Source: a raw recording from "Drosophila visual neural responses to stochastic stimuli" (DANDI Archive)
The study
The authors image neurons of the motion-detection circuit in the optic lobe of living fruit flies during visual stimulation, and change ion channel expression in single cell types to ask how the timing of inputs sets the speed tuning of motion detection.

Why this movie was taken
It is one of many recordings, from a female control fly with no manipulation listed; other flies in the set have altered sodium channel expression in Mi1. Mi1 neurons, excitatory medulla inputs to the T4 motion detectors, carry GCaMP6f (brighter when calcium rises). Two-photon imaging, 930 nm excitation, one fluorescence panel. The clip is an excerpt (raw frames 317-1096 of 10105), not chosen for content. Four raw frames are averaged into each movie frame, about 0.31 s apart for about 60 s, assuming the stated 13 Hz rate (the series header says 3 Hz, taken as an error), so fast changes are blurred. Frames appear already motion-corrected, so black margins and jumps can occur; bleaching is not corrected. Contrast is fixed; scale and orientation are not recorded. Stimulus content and times are not stored; stripes or uniform flicker are probably stray stimulus light.

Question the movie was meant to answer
How does calcium in Mi1 neurons of a control fly vary over time during a session with visual stimuli?

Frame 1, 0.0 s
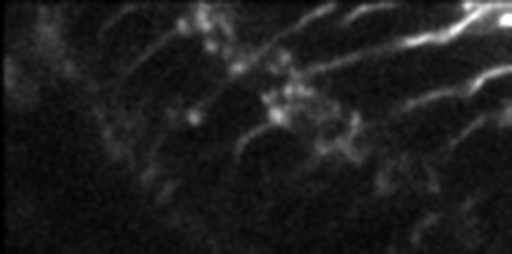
Mi1 neurons repeat once per column across the fly's medulla, each sending a neurite through the layers with arbors around M1, M5 and M9-10. From other work, L1 releases glutamate that inhibits Mi1 through chloride channels; when light increases, L1 hyperpolarizes, this inhibition lifts, and Mi1 depolarizes. Calcium entering through voltage-gated channels supports acetylcholine release onto T4 dendrites in M10, where Mi1's timing relative to other inputs helps set direction and speed tuning. GCaMP6f follows this calcium slowly, so here it should show which columns are active and for how long, but not the fast kinetics that sodium channels might shape.

In this frame the Mi1 neurites run as roughly parallel processes, several meeting an oblique band of beaded varicosities, with thinner segments continuing toward a fainter second band. Since processes appear to pass beyond the beaded band, it is probably the middle, M5 arbor, though layer identity is not certain. GCaMP6f is strongest in a few neurite shafts and neighbouring terminals at one edge, and moderate in the varicosities. One frame cannot separate higher calcium from more indicator, thicker processes or better focus, so whether these columns are responding or at rest remains open until the signal changes.

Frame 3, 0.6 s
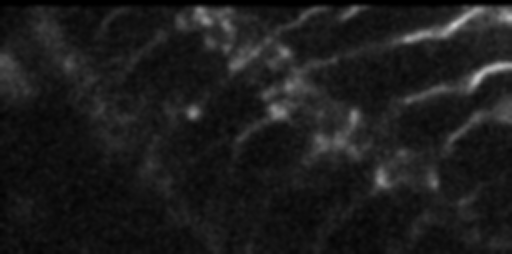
Mi1 calcium may be falling in some columns and rising in others, but the brain probably also shifted slightly in depth, so this is not yet a clear response. GCaMP6f dims within 0.3 s along the brightest neurite and in much of the beaded band, and has not recovered by 0.6 s. Over the same steps, a pair of varicosities farther along the band brightens, and a neighbouring neurite becomes easier to follow.

Opposite changes in different columns would fit Mi1's small receptive fields, with each cell following the light at its own point in visual space. However, the varicosity clusters and the neurite crossing them also change outline, as expected when different parts of the arbors enter the focal plane. The drop is also quick for GCaMP6f, which usually takes a few tenths of a second to decay. A calcium change should recur in the same varicosities while their shape stays constant.

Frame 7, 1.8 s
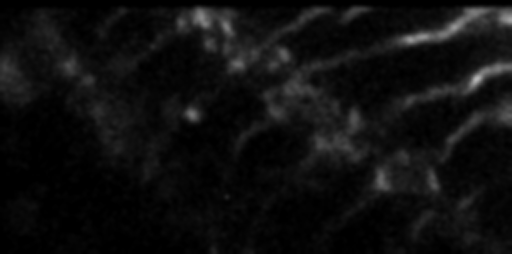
Mi1 neurons show no clear column-wide calcium response while the background light is steady. If calcium rose in one column, its shaft and varicosities should brighten together and then fade over several tenths of a second. Instead, the two strongest neurites stay bright with only modest fluctuation, and the varicosities change out of step: the one where a thin neurite leaves the beaded band fades, recovers by 1.2 s and is weak at 1.8 s, while an isolated spot beyond the band and one of the paired varicosities dim and then return. Small local calcium signals could do this, but the arbor outlines and the visible length of neurites change too, so slight depth movement remains the simpler explanation.

Between 1.5 and 1.8 s the cell-free background loses more than four fifths of its light, so the stimulus screen has probably gone dark. The varicosities dim by about a third even after allowing for that loss of stray light. If the darkening reached this column, L1 should renew its inhibition of Mi1 and calcium would fall, but one step cannot separate that from a depth shift.

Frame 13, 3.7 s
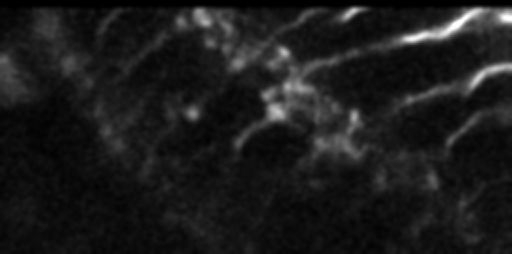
Calcium is probably rising in one Mi1 column, but mostly at a time that does not fit simple release from L1. GCaMP6f climbs along the brightest neurite, the varicosities where it meets the beaded band and the thin neurite leaving them from about 2.2 s; by 2.8-3.4 s the varicosities are about twice as bright as at 1.8 s. That linked rise along one path is what depolarization spreading through a single Mi1 cell should produce. Yet the background stays dark from 1.8 to 3.4 s, when L1 should be depolarized and keep Mi1 inhibited. A rebound, a receptive field seeing another part of the stimulus, or the brain jump at 2.8 s could explain it.

Light returns at 3.7 s, and the varicosities gain about a quarter more in that step after allowing for stray light. This smaller gain has the timing expected of a Mi1 response to light onset. The neighbouring shaft only fluctuates. Of the paired varicosities farther along the band, the one nearer this arbor fades by 2.5 s and stays weak while the other holds, as expected if columns are driven separately, though focus could also differ.

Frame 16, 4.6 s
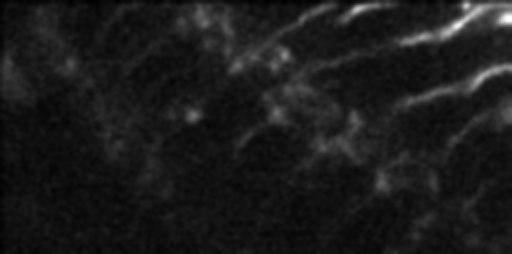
Calcium is probably falling again in the Mi1 column that rose earlier, although the light stays on. Background light is level from 4.0 to 4.6 s, so neither renewed inhibition from L1 nor lost stray light is the obvious cause. From other work, Mi1's calcium response to a light step is transient and settles to a plateau within about 2 s (PMC6845231), so a fading light-onset response could contribute as calcium is pumped out. GCaMP6f in the varicosities changes little until 4.0 s, then loses nearly 60% over two steps, along with the thin neurite leaving them and the shaft segment that meets them. The outer shaft loses about 40%.

The neighbouring column's shaft stays bright, and the paired varicosity nearer this arbor recovers from 4.0 s onward, so the loss is not uniform dimming. Depth movement remains a serious alternative: the fading varicosities also blur, another neurite near the band becomes easier to follow, and the brain jumps at 4.6 s. The signal also drops well below its level just before the light returned, which is more than a transient settling to a plateau would predict.

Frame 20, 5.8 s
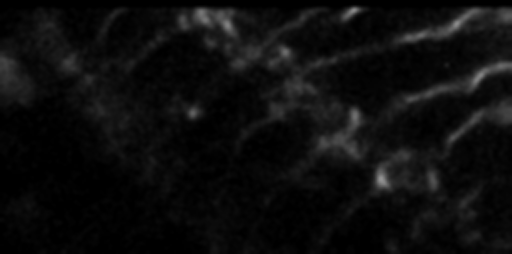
Mi1 calcium may be passing from one column to another late in this light period, although drift in depth is not excluded. In the column that rose earlier, the shaft keeps losing GCaMP6f, by nearly 40% between 4.6 and 5.8 s, and the varicosities with their thin neurite stay weak. The third neurite and the paired varicosities brighten from 5.2 s. The third neurite and the varicosity it approaches climb together, as one depolarizing cell should; the other varicosity gains the most. Background light holds until about 5.5 s and is gone by 5.8 s, so stray light cannot explain these gains. Columns looking at different points of the stimulus could follow it with different timing.

Against a purely calcium reading, the third neurite also sharpens, thin neurites beyond the beaded band become traceable, the followed varicosities change outline, and a bright terminal beside the fading shaft is largely lost between 4.9 and 5.2 s. Yet the followed shaft keeps nearly the same width while it dims, which simple loss of focus should not produce. Calcium and depth movement therefore both remain possible.

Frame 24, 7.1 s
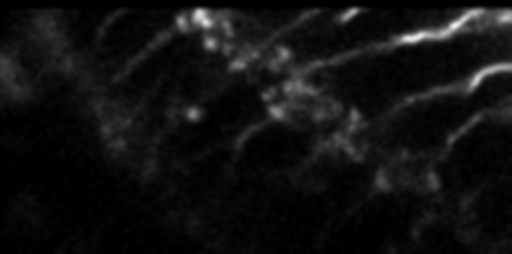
Mi1 calcium is probably rising again in the column that rose at 2.5-3.7 s, and again while the background is dark. GCaMP6f climbs along that shaft from 6.2 s, its varicosities roughly double between 5.8 and 7.1 s, and the thin neurite leaving them strengthens mainly at 7.1 s. The neighbouring shaft also recovers from 6.2 s, as does a more distant varicosity cluster from 6.5 s. The background shows no light increase over this interval, so lifting of L1's inhibition by general brightening is not the likely shared cause. A repeat in the same part of the light-dark alternation makes chance movement less likely: a rebound, a receptive field seeing a different part of the screen, or brain movement evoked by the stimulus could all produce it.

The third neurite does not follow. Of the paired varicosities, the one nearer this arbor fades by 6.5 s, as it did in the first rise, while its partner holds. Differently placed receptive fields could cause that opposition, but a focus change could repeat it too. The varicosities' lag behind their shaft is too long for voltage spreading through one small neuron, so depth movement probably contributes.

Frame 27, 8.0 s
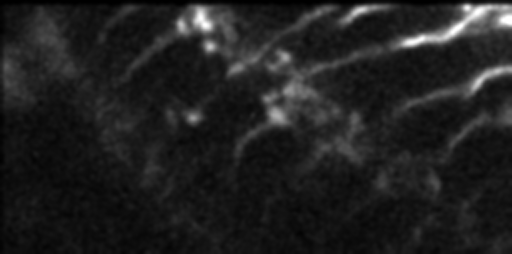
Mi1 calcium probably rises in some columns as the light returns, the best-timed candidate so far for a light-onset response. Background light starts to climb at 7.7 s and is full by 8.0 s. Over those two steps, after allowing for stray light, GCaMP6f gains over 40% in the varicosities followed since 2.5 s and in the thin neurite leaving them; the distant varicosity cluster, already climbing, peaks at 7.7 s. Light should hyperpolarize L1 and release Mi1 from inhibition. The same arbor also brightened when light returned at 3.7 s, so the timing has now repeated.

The two strongest shafts were high before the light returned and hardly change, so the response is clearest in the arbors. The paired varicosity nearer the followed arbor stays weak, so the gain is not simply general brightening. Depth still matters: the brain shifts at 8.0 s, a neurite farther along the band becomes continuous, the pair loses definition, and the extra bright terminals at the edge have largely moved into view. The timing is therefore more trustworthy than the size.

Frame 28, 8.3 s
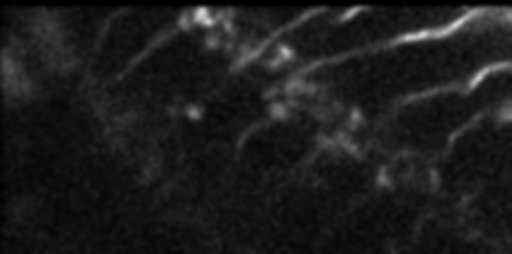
Mi1 calcium probably starts to fall while the light stays on, as it did after the previous light return. GCaMP6f drops within 0.3 s in the followed column, by about a third in the varicosities and a quarter in the shaft and thin neurite, and by a fifth in the neighbouring shaft. Background light is unchanged from 8.0 to 8.6 s, so there is no light decrease to renew L1's inhibition and no loss of stray light. A transient response to light onset that is already decaying would fit, but the step is quick for GCaMP6f, so a depth shift probably adds to it.

The paired varicosity nearer this arbor brightens in the same step, as do beads elsewhere along the band, while its partner and the third neurite change little. That varicosity has now faded when this column brightened and recovered when it dimmed in two successive light-dark cycles. Differently placed receptive fields could produce the opposition, each column following its own part of the stimulus. A brain that shifts with each cycle could also do so, and this step cannot tell them apart.

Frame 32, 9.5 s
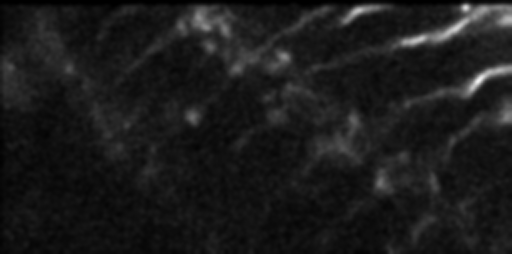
Mi1 calcium is probably falling in the arbor of the followed column while the light stays on. GCaMP6f in the varicosities and the thin neurite leaving them roughly halves between 8.3 and 9.5 s, most of it by 8.9 s. Background light holds until 9.5 s, so L1's inhibition should not yet have returned; a light-onset response that decays under steady light fits better. From other work, Mi1 calcium reaches its plateau within about 2 s of such a step (PMC6845231). The neighbouring shaft regains GCaMP6f by 8.6 s and stays bright, so its drop at 8.3 s was brief and the decline is not shared by both strong columns.

The followed shaft's outer part remains bright while its inner stretch loses about 40%. Calcium could clear faster from fine arbor branches than from a thick shaft, but a tilted or deeper focal plane would also split one cell this way. The varicosities change outline as they fade, the next cluster along the band sharpens briefly at 8.9 s, a thin neurite beyond the band becomes traceable by 9.5 s and the brain shifts, so depth contributes too.

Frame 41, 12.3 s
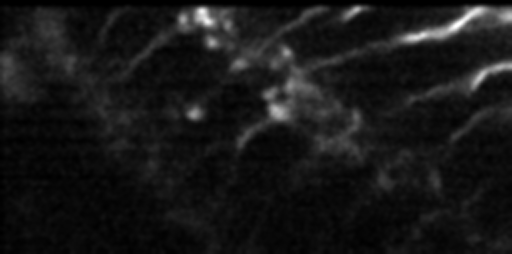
Mi1 calcium probably rises a third time in the column followed since 2.5 s, first in darkness and then with another light return. The background is dark from 9.8 to 11.4 s, and over that time GCaMP6f in the varicosities slowly doubles. This is the third climb in a dark period, so it follows the roughly 4 s light-dark alternation, although darkness should renew L1's inhibition rather than lift it. Light returns to an intermediate level at 11.7-12.0 s, and the varicosities, the thin neurite leaving them and the distant cluster each gain a further third or more after allowing for stray light. That timing fits a Mi1 light-onset response, now seen at three light returns.

The outer shaft peaks at 11.4-12.0 s and dims by 12.3 s, so it does not share the arbor's time course. The paired varicosities fade by 11.1 s and the cluster between them and this arbor dims by 12.3 s. One of the pair has peaked near the end of each light period, opposite to this arbor. A stimulus that drives columns at different times could do that, as could brain movement tied to the same cycle.

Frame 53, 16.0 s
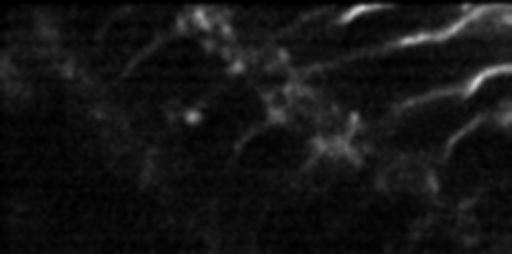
Mi1 calcium probably falls in the followed column after the last light step and stays low under steady light. GCaMP6f in the varicosities and the thin neurite leaving them drops by a third or more between 12.3 and 12.9 s, the shaft loses less, and the varicosities are at about half their 12.3 s level by 16.0 s. Background light stays at an even, intermediate level, so no light decrease renews L1's inhibition; a light-onset response that ends and adapts fits better. The varicosities keep much the same pattern as they dim, which favours calcium over loss of focus here. The isolated varicosity beyond the band stays comparatively bright, so this is not simply overall dimming.

Along the band, the next varicosity cluster recovers from 12.9 s and resolves into fine branches, while the paired varicosities return and then fade again by 16.0 s. Columns with different receptive fields could behave this way, but new branch detail shows that focus varies too. A soft patch beside the third neurite also strengthens at 12.9, 14.2 and 16.0 s and weakens between, as the brain shifts, so it is probably tissue moving through the focal plane rather than a rhythmic Mi1 response.

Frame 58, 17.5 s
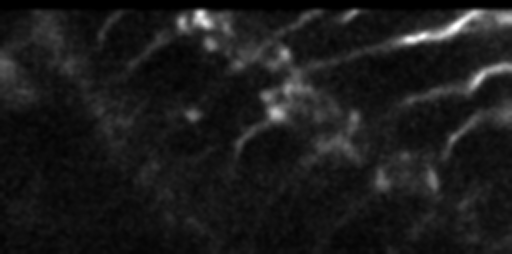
Mi1 calcium probably rises in several columns as the light changes from steady to fluctuating. From 16.6 s the background swings above and below the even level it held since 12.0 s, probably because the screen now flickers. GCaMP6f regains strength in the followed shaft from 16.6 s, and by 17.5 s the varicosities and the thin neurite leaving them are about 75-80% brighter than at 16.9 s after allowing for stray light. The third neurite, the distant cluster and the paired varicosity nearer this arbor rise too. Repeated light increments should hyperpolarize L1 again and again, lift its inhibition of Mi1 and let calcium build up, even without lasting brightening.

That varicosity now rises with this column, whereas it opposed it during the light-dark alternation. A single focal cycle would not readily reverse that relation, so the columns are probably answering the stimulus. The cluster between arbor and pair fades and the isolated varicosity stays dim, so the response is not universal. Beads sharpen and another neurite entering the band becomes traceable as the brain shifts, so focal depth may still contribute to the size of the gain.

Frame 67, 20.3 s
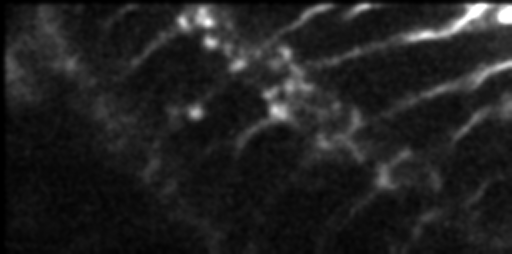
Mi1 calcium stays high in the followed column for almost 3 s while the background light keeps fluctuating. GCaMP6f in the varicosities and thin neurite holds near twice its 16.0 s level, as expected if repeated light increments keep lifting L1's inhibition before calcium can be cleared. A single-step dip at 19.4 s also touches the shafts, the third neurite, the crossed cluster and the isolated varicosity, and coincides with a brain shift; it recovers by the next step, so it is probably movement rather than a pause in excitation.

The isolated varicosity responds later. It brightens by about three quarters between 17.5 and 18.5 s, together with a band varicosity to which a faint process now links it. They probably belong to one separate Mi1 cell, whose receptive field could meet the stimulus at another time.

By 20.3 s the neighbouring shaft can be followed nearly to the band, while one of the paired varicosities gains a branch and the other fades. Such newly visible anatomy points to a tilted or deeper focal plane, but the followed arbor keeps its bead pattern throughout.

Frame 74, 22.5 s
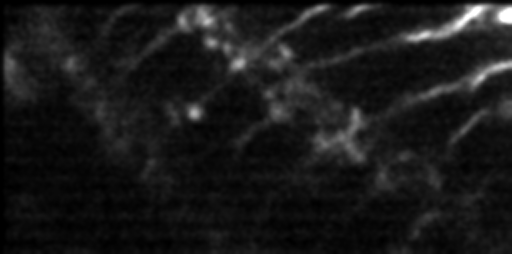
Mi1 calcium probably falls in several columns as the light becomes steady again. Background light fluctuates until about 21.5 s and then evens out at a similar mean level. GCaMP6f holds in the followed varicosities and the departing thin neurite until 21.5 s, then they lose nearly half their signal by 22.5 s; the shaft's inner stretch and the distant cluster fall with them. With fewer light increments L1 should inhibit Mi1 more continuously, and a roughly 1 s fall suits calcium being pumped out. This is the reverse of the change at 17.5 s and strengthens the reading that these columns follow the stimulus.

The outer shaft stays bright and the beads soften, so focus probably adds to the loss. The next cluster along the band resolves into crossed branches by 22.5 s, while the paired varicosities fade.

The isolated varicosity stays bright throughout, so there is no uniform dimming. A neurite entering the band now lines up with a varicosity and the faint process leading to it, strengthening the suggestion that it belongs to another Mi1 cell. Its steadiness means that this cell does not fall when the fluctuating light stops.

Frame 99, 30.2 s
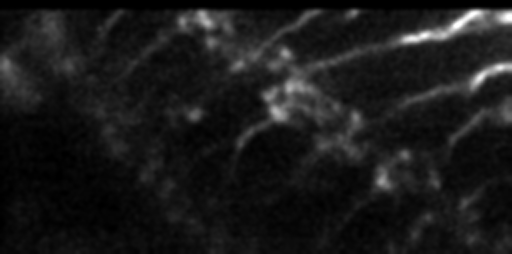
Mi1 calcium is probably low for about 5 s under steady light and rises again when the light fluctuates. GCaMP6f in the followed arbor stays near its 22.5 s level until 27.7 s, apart from a brief partial recovery around 24.0 s. Background light is even until about 26.5 s, then swings, with sharp dips at 27.4-27.7 s. The arbor, its thin neurite and the shaft's inner stretch rise from 28.0 s, and by 30.2 s the arbor is about twice its earlier level. The paired varicosity nearer this arbor starts slightly sooner and more than doubles. This repeats the response at 17.5 s in the same columns, so lifted inhibition from L1 is now a better explanation than chance return to an earlier focal depth.

The isolated varicosity falls by about 40% between 26.8 and 27.7 s, partly recovers, then dims again, as does the band varicosity linked to it. That shared course supports one separate Mi1 cell, which here changes opposite to the followed column, although its entering neurite remains clear.

The crossed branches weaken from about 25.8 s. Their own response is unclear, and small changes in depth may still add to the pattern.

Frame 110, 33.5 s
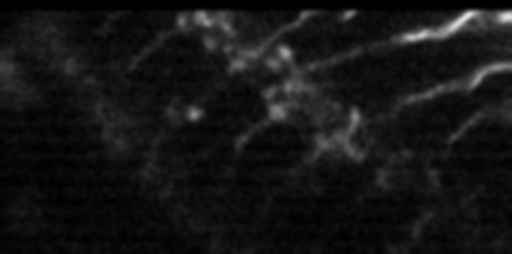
Mi1 calcium probably falls again in the followed column as the light steadies. GCaMP6f in its arbor and departing thin neurite stays high until 31.7 s, while the background still fluctuates, then drops by about a third or more at 32.0-32.3 s, when the background becomes even. Fewer light increments should let L1 inhibit Mi1 more continuously while calcium is cleared. The paired varicosity nearer this arbor loses about 40% over the same steps, and the thin neurite beyond it is lost. The fall therefore ends a response of about 4 s that began near 28.0 s, matching the course seen from 17.5 to 22.5 s.

The shaft loses less, so either calcium changes most in the arbor or a thick shaft reports it less well. The crossed branches strengthen by 32.9 s and stay sharply resolved at 33.5 s, and the isolated varicosity brightens. Separately driven columns could behave this way, though a small depth shift may help.

The neighbouring shaft points toward the crossed branches and may feed them, but its outer bend does not brighten with them, as a depolarization shared across one cell should make it do.

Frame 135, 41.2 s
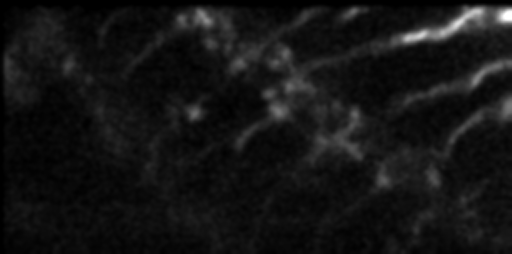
Mi1 calcium probably falls to a low under steady light and then rises for a third time as the light fluctuates. GCaMP6f in the followed arbor and departing thin neurite is nearly lost by 36.0 s while the background is even. Fluctuation returns at about 37 s, the arbor reaches twice its 36.0 s level by 37.2 s, and it is strongest at 40.3-40.6 s. The inner shaft and the paired varicosity nearer this arbor recover too, as expected if repeated light increments lift L1's inhibition. The nearby crossed branches change much less, so the column is not simply returning to focus with its neighbours.

At 41.2 s the arbor drops by a third in one step, as do the distant cluster and isolated varicosity, while the brain shifts and the bead pattern is kept. Movement during the averaged frame is a likely cause.

The isolated varicosity instead dims at 37.5 s and recovers by 38.8 s, along with the band varicosity linked to it, supporting a separate Mi1 cell. The third neurite strengthens at 37.2 s. By 41.2 s it extends toward the nearer of the paired varicosities as that becomes clearer, so those two are plausibly one cell.

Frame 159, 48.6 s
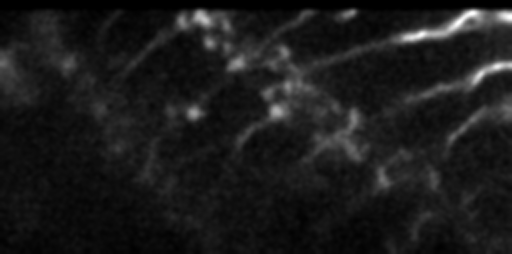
Mi1 calcium probably falls and rises a fourth time with the light, and several columns share the rise. GCaMP6f in the arbor followed since 2.5 s recovers at 41.5-41.8 s, halves at 42.2 s as the background evens out, and stays low until 46.5 s apart from a partial return peaking near 44.3 s. The background fluctuates again from about 47.4 s. The arbor and its thin neurite begin to gain just before that, at 47.1 s, and the arbor has about doubled its 46.8 s level by 48.6 s. The paired varicosities, third neurite, isolated varicosity, distant cluster and neighbouring shaft's outer bend are brighter too. Repeated light increments across the screen could hyperpolarize many L1 cells and release their Mi1 partners from inhibition.

The third neurite and the paired varicosity it approaches weaken together and recover together at 47.7 s, which supports their belonging to one cell. The crossed branches are strongest at 43.7 s and weakest at 47.4 s, just as the followed arbor returns, so some columns are driven differently or the focal plane has tilted. Finer outlines at 48.6 s show that focus still adds something.

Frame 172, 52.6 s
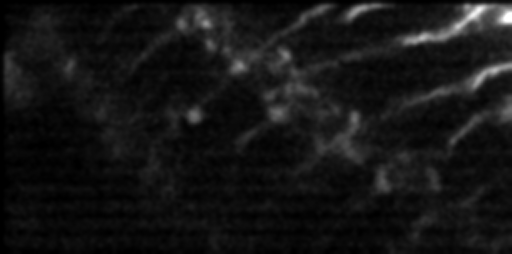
Mi1 calcium probably stays raised in the followed column until 52.0 s and then falls as the light steadies. GCaMP6f in its arbor is broadly strong from 48.6 s, along with the inner shaft and the distant cluster, while background light fluctuates most strongly near 49.8 s. Repeated release from L1's inhibition could sustain calcium over this time, after the rise that began at 47.1-47.4 s. The arbor's largest varicosity is brightest at 52.0 s, when the background is near its mean, so stray light cannot explain that peak. The distant cluster follows a different detailed course, so the columns do not simply track one common signal.

By 52.6 s the arbor has lost about 40% in two steps, and its departing thin neurite dims with it, as expected once light increments become few and L1's inhibition is more continuous. The background has settled to its even level by then. The brain also shifts at 52.6 s, the isolated varicosity dims and softens, and the neurite entering the band becomes clearer, so movement probably sharpens the drop. The neighbouring shaft's outer bend stays bright, which argues against general dimming.

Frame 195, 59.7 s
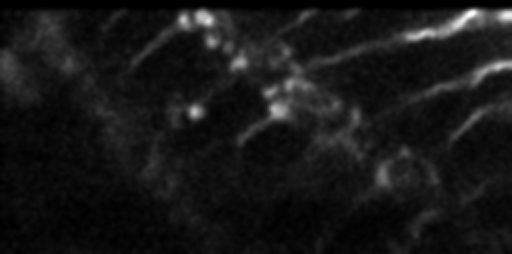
Mi1 calcium stays low in the followed column under steady light and then rises quickly as the light fluctuates again, the fifth such rise. GCaMP6f in its arbor is weakest at 54.5-55.4 s, recovers only slightly before 56.9 s, then gains over 70% between 56.9 and 57.5 s and climbs further to 59.7 s. Background swings return at 56.9 s. The quick step suits repeated lifting of L1's inhibition, and the arbor keeps its bead pattern as it brightens. The distant cluster already gains at 55.1-55.4 s, so not every column follows the same timing.

The crossed branches and the neighbouring shaft's inner stretch are strong around 55.1 s and weaker by 58.2-59.7 s, giving some support for one cell, although the shaft's outer bend changes little.

The paired varicosity nearer the followed arbor is almost lost at 55-56 s while the one nearer the third neurite remains, so the two are probably not one cell's arbor. The first returns by 59.7 s as part of a ring of fine branches that passes beside the second. The ring may therefore contain branches from neighbouring Mi1 cells.

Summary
Mi1 neurons carry light-increase signals through medulla columns. From other work, light hyperpolarizes L1, lifting its glutamatergic inhibition of Mi1, with GABA receptors also contributing (PMC6845231); calcium entry then supports acetylcholine release onto T4, and GCaMP6f reports this calcium slowly. Here, parallel Mi1 neurites meet a beaded band of arbors, probably in M5. Stray background light, taken as a proxy for the screen, alternates about 2 s bright and 2 s dark until 11.4 s. It then holds one mean level but switches between about 5 s steady and 5 s fluctuating. The followed arbor and its thin neurite rise during the dark periods, gain further at each light return (3.7, 8.0 and 11.7-12.3 s) and fall while light stays on. Later they rise near 17.5, 28.0, 37.2, 47.1-47.4 and 57.2 s, soon after or around the start of each fluctuating period, and fall near 22.2, 32.0, 42.2 and 52.3 s as light steadies. Some neighbouring arbors follow and others do not. Brain shifts and focus add to single steps.

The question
Mi1 calcium in this control fly probably varies with the visual stimulus, not irregularly. After 12 s, GCaMP6f averages about 1.6 times its steady-light level during fluctuating light in the followed arbor and twice in a varicosity farther along the band, although mean background light hardly differs. The arbor doubles with its bead pattern preserved, and its outer shaft's width does not follow the signal, so depth drift cannot be the main cause. A cycle near 10 s also recurs in five other recordings of this dataset, including other flies, which favours a stimulus over this fly's own movement. Repeated light increments lifting L1's inhibition are the likely cause, but stimulus content is not stored. The earlier light-dark cycle is less clear, because the rise in darkness does not fit a simple response to light onset and outlines change in the troughs. Averaging hides fast kinetics, and one control fly cannot show what sodium channels contribute.

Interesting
First, a varicosity farther along the band opposes the followed arbor during the light-dark cycle but rises with it during fluctuating light. The two probably have different receptive fields, with moderate confidence; local flashes while imaging both would test this.

Second, the arbor rises about 60% with fluctuating light but its outer shaft only about 20%, and clipping there is too slight to explain it. Calcium channels concentrated in the arbor could cause this, with moderate confidence; a calcium-insensitive red marker with fast volumetric imaging would test it. Part of the fainter second band, beyond the thin neurite, fluctuates with the arbor, so it may be the same cell's output arbor in M9-10.

Third, the isolated varicosity and a band varicosity rise and fall together almost throughout, yet their average hardly differs between steady and fluctuating light. They probably belong to another Mi1 cell, with good confidence; sparse labelling would confirm the connection, and local light flashes would show whether its receptive field lies elsewhere.

